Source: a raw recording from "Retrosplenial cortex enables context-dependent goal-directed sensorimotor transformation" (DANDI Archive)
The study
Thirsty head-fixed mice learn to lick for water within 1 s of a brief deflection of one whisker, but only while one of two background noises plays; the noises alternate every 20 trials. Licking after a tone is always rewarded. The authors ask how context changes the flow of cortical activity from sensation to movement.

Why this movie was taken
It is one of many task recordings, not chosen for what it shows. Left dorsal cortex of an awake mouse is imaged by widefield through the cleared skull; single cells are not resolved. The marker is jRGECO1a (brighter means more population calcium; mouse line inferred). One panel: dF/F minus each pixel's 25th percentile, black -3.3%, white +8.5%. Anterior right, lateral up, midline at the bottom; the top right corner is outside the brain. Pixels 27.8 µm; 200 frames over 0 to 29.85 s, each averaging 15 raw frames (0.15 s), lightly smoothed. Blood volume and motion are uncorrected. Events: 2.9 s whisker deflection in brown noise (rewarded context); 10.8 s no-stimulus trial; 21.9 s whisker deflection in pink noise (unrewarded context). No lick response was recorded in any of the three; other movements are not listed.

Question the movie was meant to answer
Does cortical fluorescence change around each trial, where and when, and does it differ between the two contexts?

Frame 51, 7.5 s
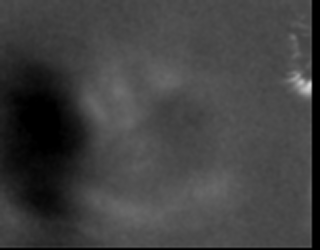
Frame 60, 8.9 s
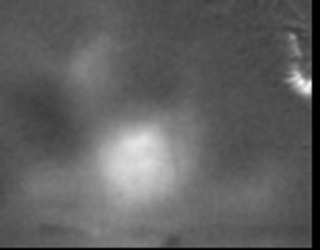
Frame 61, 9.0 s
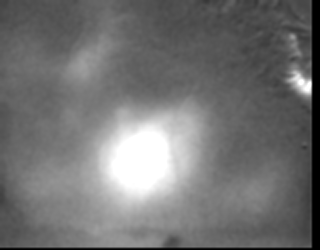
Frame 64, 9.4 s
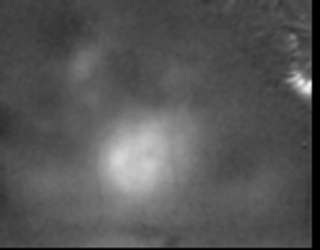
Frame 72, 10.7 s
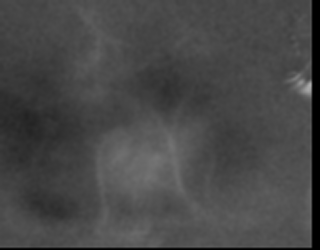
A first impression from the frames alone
Visual cortex switches off repeatedly, within a similar border, while other areas stay active. Frames: deep posterior lows at 7.5, 8.4, 10.9 to 11.8, 20.3 to 20.4 and 28.9 to 29.9 s have a similar anterior limit. The one around 7.5 s lifts almost fully at 7.7 s and then returns. In these frames none of the deep lows falls within the hindlimb-trunk bursts or the stretch from 13.3 to 19.6 s. Established: local off periods have been described in awake animals, and arousal and locomotion activate mouse visual cortex. Inference: visual cortex may enter off states on its own during quiet moments, with movement or arousal protecting it. Blinks or light changes remain possible.

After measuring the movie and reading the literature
Mouse visual cortex repeatedly and briefly dims
In an awake mouse doing a whisker task, the signal from the back of the cortex, probably visual cortex, fell sharply four times in 30 seconds; similar falls occurred in three other mice, often with falls elsewhere and sometimes alongside raised activity in movement areas.

The cause of these events could not be tested here: there are no spikes, pupil, eyelid or unclipped 100 Hz data. What is seen is a repeated fall of the calcium signal at the back of the cortex, where visual cortex probably lies.

In the main movie there are four episodes, covering 36 of 200 frames. The first three overlap well (IoU 0.67-0.82), the fourth less (0.42-0.49), and the anterior edge sits near x 84 px. Falls reach 3% within one 0.15 s frame. Fifteen frames are clipped at black, so depth is unknown.

'While other areas stay active' holds for two of the four episodes. In the other two somatosensory cortex is low as well, and at 27.4-28.5 s it goes low when posterior cortex does not. Scaled to each area's own variability, visual cortex has 30 low frames and several somatosensory and orofacial areas 21-23. Visual cortex is therefore the largest example rather than a unique one.

The lows repeat in all four other calcium movies, giving 23 episodes in four mice, 13 confined to posterior cortex among the areas tested, but only 5 of the 14 that last three frames or more. The one tdTomato clip has no bounded fall: posterior signal is never more than 0.94% below the other areas, although it does rise. Blood or motion is thus unlikely, on one control. The percentile baseline, averaging and clipping can shape counts, rhythm and edges, but cannot produce the falls.

The interpretation is half supported. A fall in neural activity is the best reading; paused spiking is inferred. Protection by movement or arousal fits this clip, and hindlimb signal is lower during lows in all five calcium movies. Against it, 7 of 23 episodes include low frames with a raised limb, motor or orofacial area; two of those are edge frames of the main movie. In PB188 at 28.3-29.0 s posterior cortex is at the floor with orofacial cortex raised. Voltage imaging also finds V1 hyperpolarized after running begins (PMC5883328). Movement itself was not measured.

The nearest known work, PMC7758730, shows synchronized fluctuations in quiet task mice by the same method, and PMC12894671 shows spontaneous 5-Hz bouts in V1. This frame rate cannot show those rhythms. Blinks remain open. The passages read of the source paper do not report the lows and its seed areas exclude visual cortex. What is left as new is a description of single bounded falls. The deciding test is to align unclipped posterior lows to eyelid, pupil and whisker video.

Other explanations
1. Change of visual input (blink, eye movement, light): 22%. For: area border, speed. Against: S1 lows of the same kind, clusters to 2 s. Not tested; eye video unavailable here.
2. Blood volume, focus or motion: 7%. For: no haemodynamic correction; the tdTomato posterior ROI rises up to +5 to +6% and exceeds other ROIs by over 2% in 13 frames, so posterior changes can be non-neural. Against: those are broad, vessel-marked rises correlating 0.9 with S1 (0.55-0.77 in calcium movies), with no matching bounded fall. One control clip only.
3. V1 hyperpolarization after running onset (PMC5883328): 6%. For: lows near limb or orofacial bursts in PB188 and PB190's other session. Against: first main low (7.4 s) precedes the burst at 8.9 s. Running was not measured.
4. Ripple-linked deactivation (PMC9876570): 3%. It is strongest in retrosplenial cortex; these lows are stronger laterally. No hippocampal recording.
5. Distinct sleep-like off period confined to visual cortex: 2%. Needs spikes; only 13 of 23 episodes are confined among tested ROIs, 7 of the 13 from PB177's short lows.

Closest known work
Nearest: PMC7758730 (opened). Same: widefield calcium, task mice, spontaneous synchronized fluctuations in the quiet pre-stimulus period in visual and somatosensory cortex, tied to misses and small pupils. Differs: band power, not maps of single falls. Left as new: only a description of single, bounded falls with a recurring border in jRGECO1a movies of 4 mice.
PMC12894671 (opened): spontaneous 5-Hz V1 voltage bouts of about 0.5 s; evoked bouts include a hyperpolarizing phase and co-occur in retrosplenial cortex. Differs: voltage, rhythm.
PMC5883328 (opened): running depolarizes then hyperpolarizes V1 and hyperpolarizes S1b and LM. Differs: running-linked.
PMC9876570 (opened): awake ripple-linked deactivation, strongest in retrosplenial cortex.
PMC8815448 and PMC5444194: tried, not in the open collection; leads only.
PMC5593855 (abstract only): cites local off states in awake rats.

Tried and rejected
Repeated frames: none. tdTomato as source of the falls: no comparable event. Trial locking: no. Corner flicker as movement proxy: inconsistent (main p 0.20; opposite direction in the other PB190 session). Scaling by ROI variability went partly against visual uniqueness: in PB187 S1 had more z-lows than visual (23 v 20), in PB177 nearly as many (9 v 10). In PB187 the most-often-low pixel was at the midline edge, not posterior. Confinement: 13 of 23 episodes overall, but 5 of 14 lasting at least 3 frames. Medial partner: fast correlation 0.49-0.64 v 0.29-0.53 for a control patch, suggestive only.
Processing: subtracting a fixed percentile per pixel shifts zero and so decides which frames count as 'below -1.5%', but cannot create a one-frame fall. 0.15 s averaging and smoothing can merge or alias faster rhythms and blur borders. Display clipping flattens troughs and can sharpen an apparent edge. The 30 s excerpts were not chosen for this, but cannot give session rates. Thresholds differed (-1.5%; -1.3% for tdTomato) because display floors differ.

